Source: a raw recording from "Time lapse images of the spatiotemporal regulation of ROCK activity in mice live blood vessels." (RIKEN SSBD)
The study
The authors image subcutaneous arterioles of living mice by two-photon microscopy before and after focal laser ablation. Across the dataset, mice carry a FRET biosensor for ROCK, ERK or PKA, or a calcium sensor in smooth muscle; some receive fasudil, hexamethonium, atropine or PBS.

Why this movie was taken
It is one of several control-group recordings in a collection that also includes ablation movies from mice given hexamethonium (ganglionic nicotinic blocker) or atropine (muscarinic blocker), presumably for comparison. Single panel, one optical plane. Grey is tissue fluorescence, the sum of two near-identical emission channels, probably a widely expressed FRET biosensor (label not recorded); it shows structure, not enzyme activity. 0.349 µm/pixel, field 179 x 89 µm; 88 frames, 1.13 s apart, 0 to 98 s. Frames 1-25 are baseline; 26-38 are black, with no images. Ablation is inferred to fall in this pause, at an unrecorded moment; imaging resumes at frame 39 (43 s). The saved target, presumably the ablation site, is 53% across and 42% down. Frames are means of two raw frames, aborted scans dropped, smoothed, fixed contrast, without motion or focus correction, so shifts of stage or focus can mimic change. Oblique streaks in the lumen are probably moving blood cells.

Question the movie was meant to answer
Does the arteriole's structure or width differ before and after focal laser ablation in a control mouse, and if so, where and when?

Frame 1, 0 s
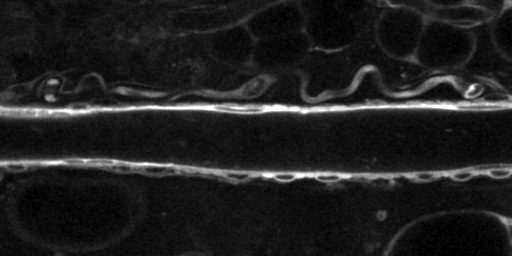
The arteriole is at rest and open: its two walls run nearly parallel around a dark lumen roughly 14 to 22 µm wide, with no local pinch. The narrower end may reflect true calibre or how the optical plane cuts the vessel.

An arteriole is a thin endothelial tube wrapped by circumferential smooth muscle. In the far wall from the target, the row of dark ovals bulging outward is probably smooth muscle nuclei cut across, spared by a sensor kept in the cytoplasm. The long, flat dark profile in the target-side wall lies along the flow axis, as endothelial nuclei usually do. Large dark spheres with thin rims are adipocytes, their lipid displacing the cytoplasm. The wavy cellular strand beside the vessel could be a nerve with Schwann cells, a collapsed capillary or stromal cells; shape alone cannot decide.

In arterioles generally, calcium-driven myosin phosphorylation contracts the muscle, while ROCK sustains force by inhibiting myosin phosphatase; sympathetic nerves and endothelial signals adjust that tone. The ablation, presumably aimed at the target-side wall near mid-vessel, asks whether local injury makes the muscle constrict, and how far this spreads. With no blocker noted for this control, neural transmission should be intact. Tone must be judged from lumen width, since this signal does not report ROCK activity.

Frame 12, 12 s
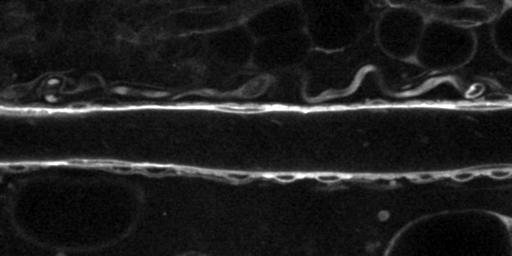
The arteriole holds its tone through these 12 s of baseline: no pinch forms, and the smooth muscle nuclei in the far wall keep their spacing and outward bulge. Muscle force is therefore probably balancing blood pressure. Faint streaks in the lumen differ from frame to frame, as expected if blood cells are passing through an open, perfused vessel.

The apparent lumen nevertheless breathes along the whole segment about every 5 to 6 s, by about 3 µm at the narrower end and 1 to 1.5 µm elsewhere. It is narrowest at about 5 and 10 s, when the wall at the narrower end looks thick, and widest at about 7 and 12 s. Vasomotion at a similar pace, about 0.25 cycles per second, occurs in ear arterioles of conscious mice (PMC4188025), so the period alone cannot decide. Here neighbouring adipocyte rims and the loops of the wavy strand change in step with the width, though, and muscle contraction should not alter fat cells. Breathing or slow tissue motion probably moves the curved wall through the optical plane. A later width change must exceed this wobble to count as contraction.

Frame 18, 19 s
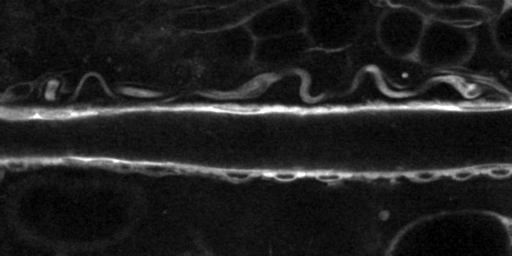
The arteriole still shows no convincing constriction. From 12 to 19 s the lumen at the narrower end falls from about 15.5 to 12.5 µm as the target-side wall there looks thicker, and mid-vessel narrows too, by about 1 to 1.5 µm from roughly 20 µm. The smooth muscle nuclei of the far wall keep their places, and the wall's outer border hardly moves inward, whereas contracting circumferential muscle should reduce the outer diameter as well.

The neighbouring strand changes at the same time: a faint loop becomes a complete arch and two bright spots join into one rod. The optical plane is therefore probably grazing more of the curved wall. The strand now looks like a continuous, slack cord, which suits a small nerve bundle but does not prove it.

The vessel stays in this narrower state from about 15 to 19 s without the rebound seen in the first cycles, so persistence alone is a weak test. A true constriction should narrow the outer contour without matching changes in the surroundings.

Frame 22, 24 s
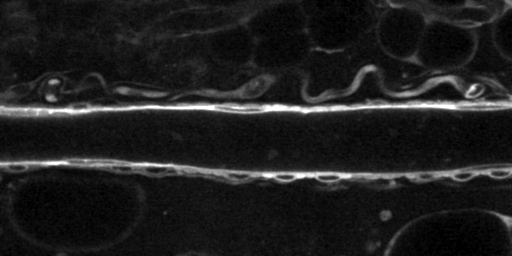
The arteriole keeps its resting calibre as baseline nears its end. The apparent narrowing reverses step by step between 20 and 24 s: the target-side wall at the narrower end thins and its lumen reopens from about 12.5 to 15 µm, while mid-vessel regains about 1 µm. A return this gradual could be muscle relaxation by its speed alone. The surroundings revert in step with it, however: the neighbouring rod splits into two spots, its arch breaks up and an adipocyte rim sharpens. This supports tissue movement through the optical plane over a change in tone.

The plane now seems to cut the wall closer to its mid-line. An oval profile bulges outward from the target-side wall, probably a smooth muscle nucleus, and the far wall shows a flat profile on its luminal side, probably endothelial. A dark oval inside a swelling of the strand suits a cell nucleus, Schwann or otherwise. Faint, changing profiles in the lumen fit continued blood flow. Baseline width at this end thus varies by about 3 µm, and elsewhere by 1 to 1.5 µm, without evident contraction.

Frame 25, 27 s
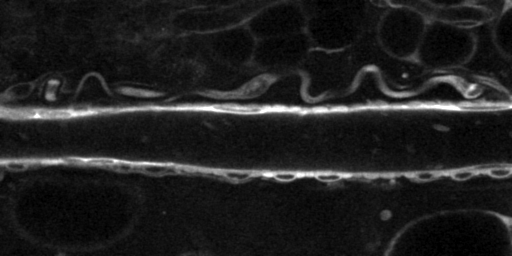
The arteriole reaches the end of its baseline without convincing constriction. Mid-vessel stays about 19 to 20 µm wide, and the smooth muscle nuclei of the far wall keep their places. At the narrower end, the target-side wall thickens again between 25 and 26 s, cutting the lumen by about 1.5 µm, while mid-vessel loses about half that. The outer contour does not draw in as circumferential shortening should make it do. The neighbouring arch becomes complete and the two spots start to merge, while nearby adipocyte rims fade or appear.

This return of the 15 to 19 s state suggests tissue moving back through the optical plane, perhaps slowly with the animal's body, rather than vasomotion. The bright triangular point that sharpens inside the thickened wall is probably where neighbouring wall cells meet, seen in a more grazing cut.

Short oblique profiles, clearest at 26 and 27 s, are probably blood cells, so the vessel seems perfused before the pause. Because baseline ends in this grazing state, any later width is best compared with baseline frames in which the strand looks the same.

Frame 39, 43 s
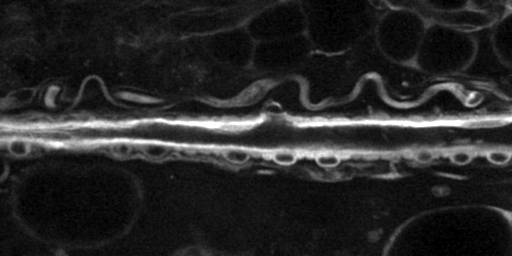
The arteriole has constricted along the whole imaged segment, the first convincing contraction in this movie. Near mid-vessel the lumen falls from about 20 µm to 4-8 µm, and the narrower end almost closes. Both outer contours draw in, the far wall's smooth muscle nuclei moving inward by 6-7 µm and rounding up while their spacing along the vessel barely changes, and the walls thicken. The shrinking vessel also pulls its surroundings after it, the strand by about 4-5 µm and the nearer fat by about 2 µm, as expected if loose connective tissue ties them to the wall. This fits circumferential muscle shortening, not a shifted optical plane.

At the target, the wall has a dim gap topped by a dark, thin-rimmed dome, and the lumen stays wider, about 8-9 µm. The injured muscle there has probably lost its cytoplasm and contractile force; the dome, left near the old outer border of the wall, could be a membrane bleb or a laser-made cavity.

Contraction tens of micrometres from the wound implies a spreading signal, perhaps calcium or depolarisation through gap junctions, released mediators or nerves. Its onset fell in the unimaged pause, so neither speed nor the roles of calcium and ROCK can be read here.

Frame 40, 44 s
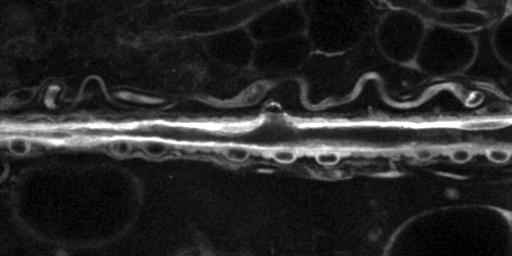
The arteriole is still contracting along its whole imaged length rather than holding a finished constriction. In about a second the far wall's smooth muscle nuclei all shift inward by roughly 0.6-1 µm, and look deeper and rounder, as expected when their cells shorten around the vessel. The lumen narrows by a similar amount on both sides of the wound: from roughly 5.5 to 4.5 µm toward the narrower end, and from about 6 to 4.5 µm beyond the target. The fat holds position and the strand is drawn slightly further toward the vessel, which makes a shift of the whole tissue an unlikely cause.

The injured wall itself adds little, and the lumen beneath its dim gap remains the widest, supporting a local loss of contractile muscle. Even so, that lumen loses about 1 µm, because the muscle in the opposite wall pulls in. The dome's dark interior looks smaller, perhaps because a bleb or cavity is shrinking.

Muscle is therefore probably still cycling its cross-bridges on calcium-driven myosin phosphorylation. ROCK may help sustain this force, but width cannot show it. With so narrow a lumen, blood flow is probably much reduced.

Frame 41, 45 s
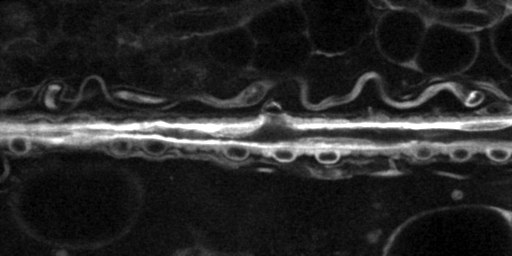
The arteriole keeps constricting on both sides of the wound. Between the target and the narrower end, the lumen loses another 1 µm or so in about a second, from roughly 4 to 3 µm, and at the narrower end itself the walls meet. The far wall's smooth muscle nuclei shift inward by about 0.4-0.7 µm along the whole segment, without closing up along the vessel, as circumferential shortening predicts. Beyond the target, the far wall's inner face bulges inward and takes about 1 µm from the lumen. A slight focus change, seen in the strand's sharper nucleus and a shifted spot in the fat, may add to these small steps.

At the wound, the lumen stays widest beneath the persistent dim gap, but it too narrows, from about 7 to 5 µm, as the opposite wall moves in. A dimmer tongue of wall beside it nearly meets the far wall, probably thickened muscle with endothelium pushed inward. The dome changes little, so its shrinkage is unconfirmed.

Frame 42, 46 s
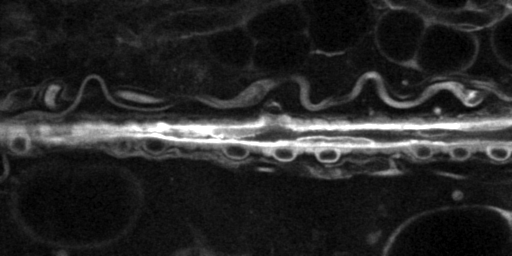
The arteriole remains strongly constricted, but this second gives no clean measure of further contraction because the tissue has moved through the optical plane. The strand's nucleus drops out of view, its arch becomes complete and new spots appear in the fat. The almost closed lumen at the narrower end, where the wall is now blurred, is therefore probably a grazing cut at least in part. The smooth muscle nuclei of the far wall still creep inward, by about 0.2-0.5 µm near mid-vessel, so contraction is probably slowing.

The new plane suggests that the lining is crowding the lumen. The tongue beside the wound resolves into a paler flat profile with a bright luminal edge, at the place where a flat endothelial nucleus lay in the target-side wall before ablation. A similar profile, over 25 µm long, lies on the far wall just beyond the target. Both are probably endothelial cells or their nuclei, so the tongue may be more endothelium than the thickened muscle I proposed.

At the wound, the lumen shrinks from about 5 to 4 µm and the dim gap partly fills, but the plane shift could explain both, as well as the smaller dome.

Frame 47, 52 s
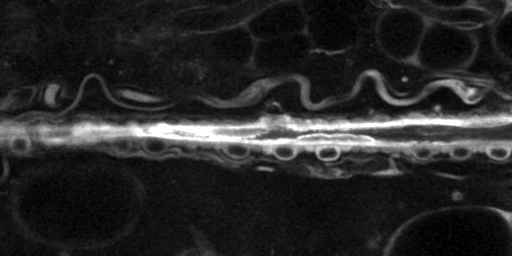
The arteriole's constriction now levels off around the wound, while the segment beyond the target starts to reopen. Tissue moves out of plane at 48-50 s and returns, so 46-47 s and 51-52 s are the fairest comparison. The smooth muscle nuclei opposite the wound and toward the narrower end move inward by less than about 0.5 µm more, so their cells are probably near full shortening. The lumen at the wound stays around 4 µm or slightly less, and toward the narrower end the walls crowd together until almost no lumen shows. The long endothelial profile just beyond the target is lifted inward and its edge looks crinkled, perhaps because shortened muscle cells push up ridges beneath it.

Farther beyond the target, the lumen widens from about 3.5 to 5 µm. The target-side wall's outer contour moves outward, and the strand and nearby fat spring back about 1 µm with it. This suggests early muscle relaxation, though blood displaced from the tighter segment could stretch the wall passively. Probably the constricting signal fades sooner away from the injury.

The wound's gap and dome became larger again at 48-50 s, so their shrinkage at 46 s was mostly sectioning.

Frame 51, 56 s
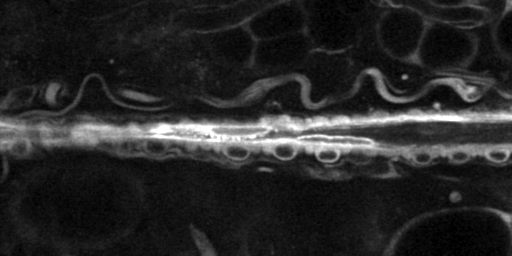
The arteriole keeps its split response: beyond the target the muscle probably goes on relaxing, while the stretch from the wound toward the narrower end stays almost closed. Beyond the target, the lumen grows steadily from about 5 to 7.5 µm. The walls move apart in opposite directions, the far wall's smooth muscle nuclei shift outward by about 1-1.5 µm, and small spots in the fat on both sides are nudged away. A shifted plane would not easily do this, and the widening persists through tissue movement at 53-54 s. At the far tip of the narrower end a muscle nucleus also begins to move outward by 56 s, a first hint of relaxation there, though the plane shifts at that moment.

The reopening also advances toward the wound. A wedge of lumen widens over the squeezed endothelial profile, whose crinkled edge becomes slightly smoother. The nuclei nearest the wound hardly move, so that muscle probably still holds force.

A faint profile stays in nearly the same place in the widening lumen, suggesting sluggish or stopped flow, though pressure could still help distend it. The dome and wound gap fade at 56 s, but the plane shifts then, so healing cannot be inferred.

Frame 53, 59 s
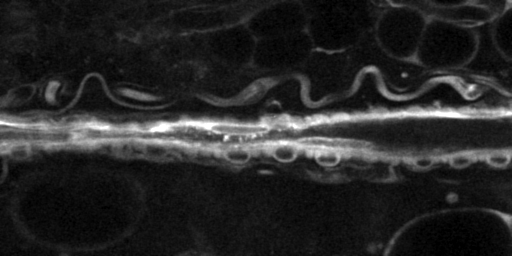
The arteriole now relaxes along its whole imaged length, fastest beyond the target, probably as muscle force falls and blood pressure distends the softened wall. The lumen there widens from about 8 to 11 µm, mostly between 57 and 59 s. Both outer contours move outward, and the far wall's smooth muscle nuclei shift by 1.5-2 µm and flatten, as expected when their cells lengthen around the vessel. The neighbouring strand follows outward by about 1 µm.

Toward the narrower end the far wall's muscle nuclei also move outward, by about 1.5-2 µm, and a slit of about 2-3 µm separates the walls near the wound. An adipocyte rim sharpens at the same step, so sectioning may help reveal the slit, but it would not carry the row of nuclei outward while the opposite tissue moves the other way. The nucleus opposite the wound moves least, by about 0.7 µm, so muscle there is probably the slowest to let go.

The wedge of lumen advances toward the wound and the squeezed endothelial profile settles into the far wall, its crinkled border now indistinct. Release of circumferential compression would do this, though defocus may help. A row of bright beads lines the opposite lining beside the wound.

The dome is clearer again, so its fading at 56 s was not repair. The wider lumen no longer shows the lingering profile, but resumed flow cannot be confirmed.

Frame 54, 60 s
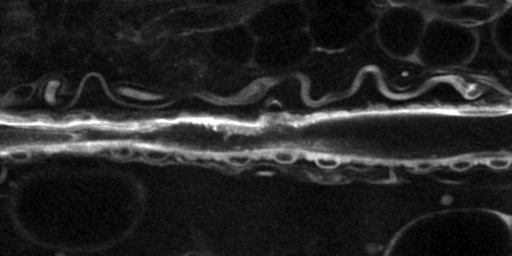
The arteriole now has an open lumen along its whole imaged length. Beyond the target it widens from about 11 to 14.5 µm in about a second; just on the wound's narrower side a slit of about 3 µm becomes roughly 7 µm, and at the wound itself the lumen reaches only about 4-6 µm. The far wall's smooth muscle nuclei move outward by 1-1.5 µm at every position and flatten, while the fat barely changes.

These nuclei moved outward at nearly the same pace in the second before, so muscle relaxation is continuous rather than sudden; the lumen seems to spring open partly because touching walls part only at the end. Falling tone probably lets pressure push the walls apart, and each gain in radius raises the wall tension that pressure generates, which would keep the opening fast. The side that relaxed first may feed it with blood.

Beside the wound, the target-side lining is ragged, with a tag hanging into the lumen. This could be torn or still-wrinkled endothelium, or adherent platelets. The dome persists, and restored flow is not shown.

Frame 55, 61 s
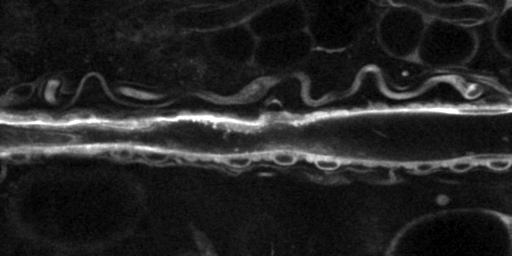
The arteriole keeps opening, but more slowly than in the last second, suggesting that the fast distension is giving way to smaller gains. The largest gains now flank the wound, where the lumen grows by about 2 µm on each side: from 7 to 9 µm toward the narrower end and from roughly 9 to 11 µm just beyond the target. The tightest stretch near the narrower end gains somewhat less, to about 4-5 µm, and farther beyond the target the lumen gains only about 1 µm, to roughly 15-16 µm. The far wall's smooth muscle nuclei again move outward, by about 0.3-0.8 µm, as their cells lengthen. An adipocyte rim fades and a new profile appears in the fat, so sectioning may contribute.

The ragged target-side lining now resolves into small, fairly regular teeth about 3-4 µm apart along the vessel, and its tag is shorter. Such regularity suits ridges in a lining still crowded by the shortened muscle better than torn endothelium, though adherent platelets remain possible.

A short oblique streak in the wide segment probably marks a moving blood cell, a first hint of returning flow.

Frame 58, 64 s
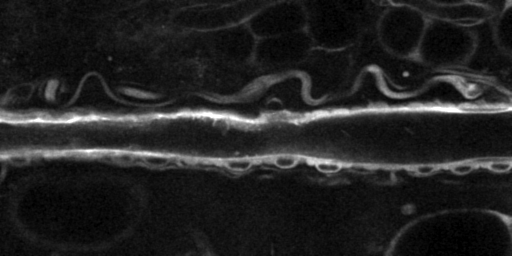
The arteriole now frees its tightest stretches, at the narrower end and at the wound. Toward the narrower end the lumen widens from about 5 to 9 µm, and around the wound it gains about 3 µm or more. Little lumen is gained until 63 s, while tissue movement blurs the wall; the jump follows by 64 s. The far wall's smooth muscle nuclei keep moving outward throughout, by 1-2 µm in all, and flatten, so muscle cells are probably lengthening steadily as pressure distends them, and part of the jump is the tissue returning to plane. A U-shaped profile inside the narrow lumen disappears at the same step; it was probably lining raised into the lumen and now flattened, though sectioning may contribute. Beyond the target the lumen gains roughly 1 µm, still short of its baseline.

The tag beside the wound was longer again at 62-63 s, so its shortening at 61 s was probably sectioning. At 63 s a flat profile, probably an endothelial nucleus, lies behind the toothed edge, favouring wrinkled rather than stripped endothelium. Two short oblique streaks in the wide segment strengthen the case for moving blood cells.

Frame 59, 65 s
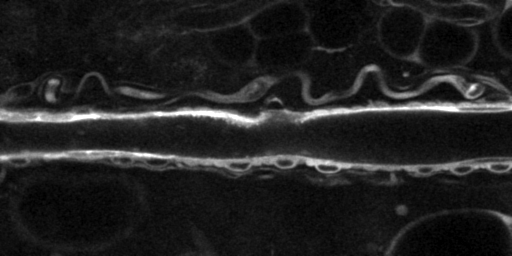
The arteriole now gains calibre only slowly. Between the wound and the narrower end the lumen widens by about 1-1.5 µm, to roughly 10-13 µm, while beyond the target it gains less. The far wall's smooth muscle nuclei there move outward by about 0.3-0.7 µm and the target-side outer contour stays put, so much of the apparent gain is probably sectioning. The neighbouring rod again splits into two spots and the strand's nucleus sharpens, as at baseline when the plane cut nearer the wall's mid-line. Against about 15 µm then, the narrower end is still about 5 µm short, so its muscle probably holds tone.

This cleaner cut shows the lining beside the wound as a fine comb of teeth, with the hanging tag almost gone, favouring wrinkled endothelium in a stretch that is not yet fully distended. Circumferential shortening folds a lining mainly lengthwise, so teeth spaced along the vessel may instead mark ridges over single contracted muscle cells or short endothelial projections. The bright lining stops at each side of a dim gap about 12-14 µm long. Cells there have probably lost their cytoplasm, yet the pale gap still closes off the lumen, and no leak is evident.

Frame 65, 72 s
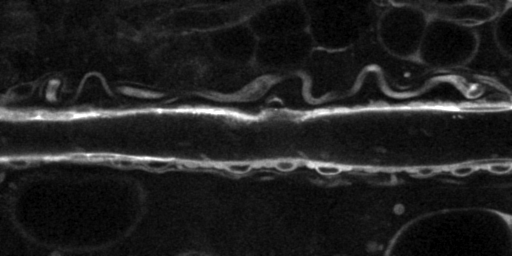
The arteriole is still dilating, now slowly and along its whole imaged length, as residual muscle tone probably fades and pressure stretches the wall. From 65 to 72 s the lumen gains most around the wound, about 2 µm, against about 1.5 µm toward the narrower end, reaching 11-12 µm, and under 1 µm farther beyond the target. The far wall's smooth muscle nuclei move outward by 0.5-1 µm, most opposite the wound, where muscle is slowest to relax. Tissue shifts through the plane at 68-71 s and only partly returns, so the smallest gains are uncertain. The narrower end still falls short of its roughly 15 µm.

The nucleus directly opposite the wound starts to lose its dark interior: sensor signal inside it rises from about 0.4 to 0.5 of its rim, while its neighbours stay dark. The cytoplasmic sensor may be entering the nucleus of a muscle cell also hurt by the laser.

Short paired streaks appear in the lumen at different places in successive frames, especially at 71 and 72 s, making resumed flow more likely. A bright dot beside the far wall at 69-71 s lies where one lay at 61-64 s and shows only in grazing cuts, so it is probably attached, perhaps a platelet or an endothelial projection.

At the wound, the dim gap, dome and inward dip persist. The comb-like lining looks shallower, as expected if a wrinkled lining is being stretched smooth.

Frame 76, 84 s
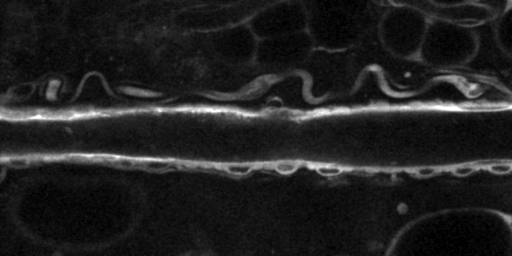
The arteriole is still dilating very slowly, most around the wound, so muscle tone and blood pressure are probably nearing a new balance. Comparing frames with a similar cut, the lumen around the wound gains about 2 µm between 72 and 81 s, partly because the inward dip in the target-side wall flattens, while the narrower end and the segment beyond the target gain about 0.5 µm each. The opposite smooth muscle nuclei move outward by about 0.7-1 µm by 84 s. At 84 s the tissue has slipped back to a grazing cut, with the rod joined and the arch near-complete. The narrower end then measures about 11 µm, against about 12.5 µm in the same baseline state. The remaining deficit of roughly 1.5-2 µm is perhaps residual tone.

The nucleus opposite the wound goes on filling with sensor, to about 0.65 of its rim, through every shift of plane and with its neighbours still dark. That makes a lasting change in this cell likelier than sectioning, probably a failing nuclear barrier, though no death marker is present.

Short oblique streaks keep appearing at new positions in the lumen, supporting continued flow. The dim gap and dome persist beside a faintly toothed lining. Recovery of calibre thus does not require repair of the injured wall, and no second constriction appears.

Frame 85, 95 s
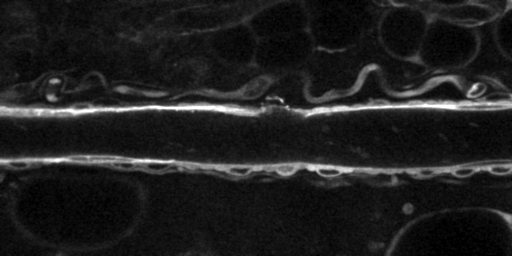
The arteriole is close to its resting calibre, and its muscle shows little further relaxation except around the wound, where the lumen creeps wider by about 1 µm. The apparent step from 93 to 95 s, from about 10.5 to 14 µm at the narrower end and 15 to 17 µm just beyond the wound, comes as the neighbouring rod splits, its arch breaks up and oval nuclear profiles appear in the target-side wall. The plane is therefore cutting nearer the wall's mid-line. Against that baseline state, the narrower end and the far segment beyond the target still lack about 1.5 µm and the wound region about 3 µm, supporting slight residual tone that is greatest near the injury.

In this cleaner cut, the lining beside the wound is thin and almost smooth. Its comb-like teeth were therefore probably wrinkles or ridges in a crowded lining that distension has pulled out.

The nucleus opposite the wound is now nearly as bright as its rim, about 0.75 of it, while neighbouring muscle nuclei remain dark. That cell has probably been damaged, yet its wall segment has still relaxed.

The injured wall keeps its dim gap, now topped by bright granules, perhaps cell debris or platelets. A thin-rimmed pouch dips into the lumen there at 90 s and is gone at 91 s, so no growing plug is established. Scattered oblique streaks at 91-95 s fit continuing blood flow.

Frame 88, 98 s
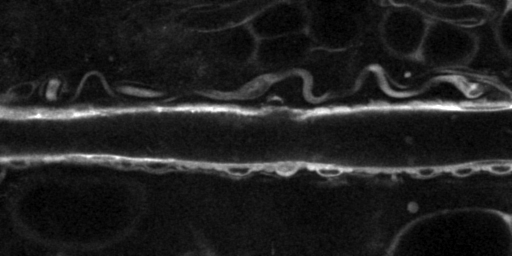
The arteriole ends the recording in a nearly steady state, with no second contraction. The lumen at the narrower end shrinks from about 14 to 12 µm, mostly between 95 and 97 s, but the rod rejoins and the arch completes over the same steps, while the far wall's smooth muscle nuclei barely move. The tissue has therefore slipped back to the grazing plane. Against that baseline state, the narrower end still lacks about 1 µm, the segment beyond the target about 1.5 µm and the wound region about 3 µm. The deficit is greatest near the wound in this cut, as it was in the mid-line cut, which supports slight residual tone or stiffening there.

The bright triangular point seen before ablation is back in the wall, so the wall cells there probably kept their contacts. The strand now runs unbroken past the wound, so if it is a nerve, no complete severing is evident.

The nucleus opposite the wound has filled almost to the brightness of its rim, while its neighbours stay dark. The dim gap persists under a thin cap; the granules leave view with the plane change. The muscle has thus constricted along the vessel and largely relaxed within about a minute, without visible wall repair.

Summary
An arteriole sets its calibre by balancing circumferential smooth muscle force against blood pressure. Through baseline (0-27 s) the vessel stayed open, about 19-21 µm wide at mid-vessel, and its width changes of 1-3 µm followed tissue moving through the optical plane. By 43 s the muscle had constricted the whole imaged segment, with thick walls, rounded muscle nuclei, a lumen of 4-8 µm near mid-vessel and the neighbouring strand and fat pulled after it. The injured wall, marked by a dim gap, took little part itself, though muscle opposite it contracted. Constriction deepened until about 46-47 s and held around the wound and toward the narrower end until about 56 s, while the segment beyond the target was already reopening from about 52 s. From 56 to 60 s the muscle relaxed along the whole segment, the stretches at the narrower end and wound opened by 64 s, and muscle opposite the wound relaxed last, probably as falling tone let pressure distend the wall. Dilation then slowed. By 98 s the vessel was near its resting calibre and probably perfused, but the wound gap remained and a muscle nucleus opposite it had filled with sensor. ROCK and calcium may drive such a response, but neither was measured here.

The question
The movie answers partly. Width clearly differs: every baseline frame shows an open vessel, whereas 43-56 s shows constriction along at least the imaged 179 µm, deepest toward the narrower end. Frames at 60 and 64 s show reopening, and 98 s shows near-recovery, with roughly 1-1.5 µm still missing at both ends and about 3 µm at the wound. Structure also differs: a local wall gap and dome persist from 43 to 98 s. The movie cannot give onset, spread or early timing within the pause, because ablation was not imaged or timed. Plane shifts make changes under about 1.5 µm, or 3 µm at the narrower end, uncertain. One vessel cannot establish the control response or show whether nerves contribute. Two other control recordings differ: in one the vessel narrows less and a plug grows at the target, in the other a similar dome forms and part of the vessel is still narrow at about 90 s.

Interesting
1. The segment beyond the target relaxed first, the rest followed within seconds, and muscle opposite the wound was slowest. The constricting signal may fade sooner away from the injury, or wall stiffness or pressure may differ along the vessel. The order is fairly certain, the cause is not. In brain arterioles, brief direct depolarisation of mural cells gives constriction that relaxes within 30 s (PMC9481242), so a short signal could suffice. Calcium imaging with pressure or flow measurement, with the ablation site moved, would test this.

2. The lining formed a comb of teeth, 3-4 µm apart along the vessel, beside the wound during reopening and was nearly smooth by 95 s. A crowded lining probably wrinkles and then stretches out, but circumferential shortening alone should fold it lengthwise, so ridges over single muscle cells or endothelial projections may explain the teeth better. My confidence in wrinkling is moderate; adherent platelets could contribute. Endothelial membrane and platelet labels in fast volume imaging would separate them.

3. The muscle nucleus opposite the wound excludes signal through about 65 s, then fills steadily from about 0.4 to 0.85 of its rim by 98 s, while its neighbours stay dark through the same plane shifts. The filling is fairly certain. The sensor has probably entered a damaged nucleus, though cytoplasm over it or rising signal in the nucleus cannot be excluded. Z-stacks with nuclear and cell-death dyes would decide.

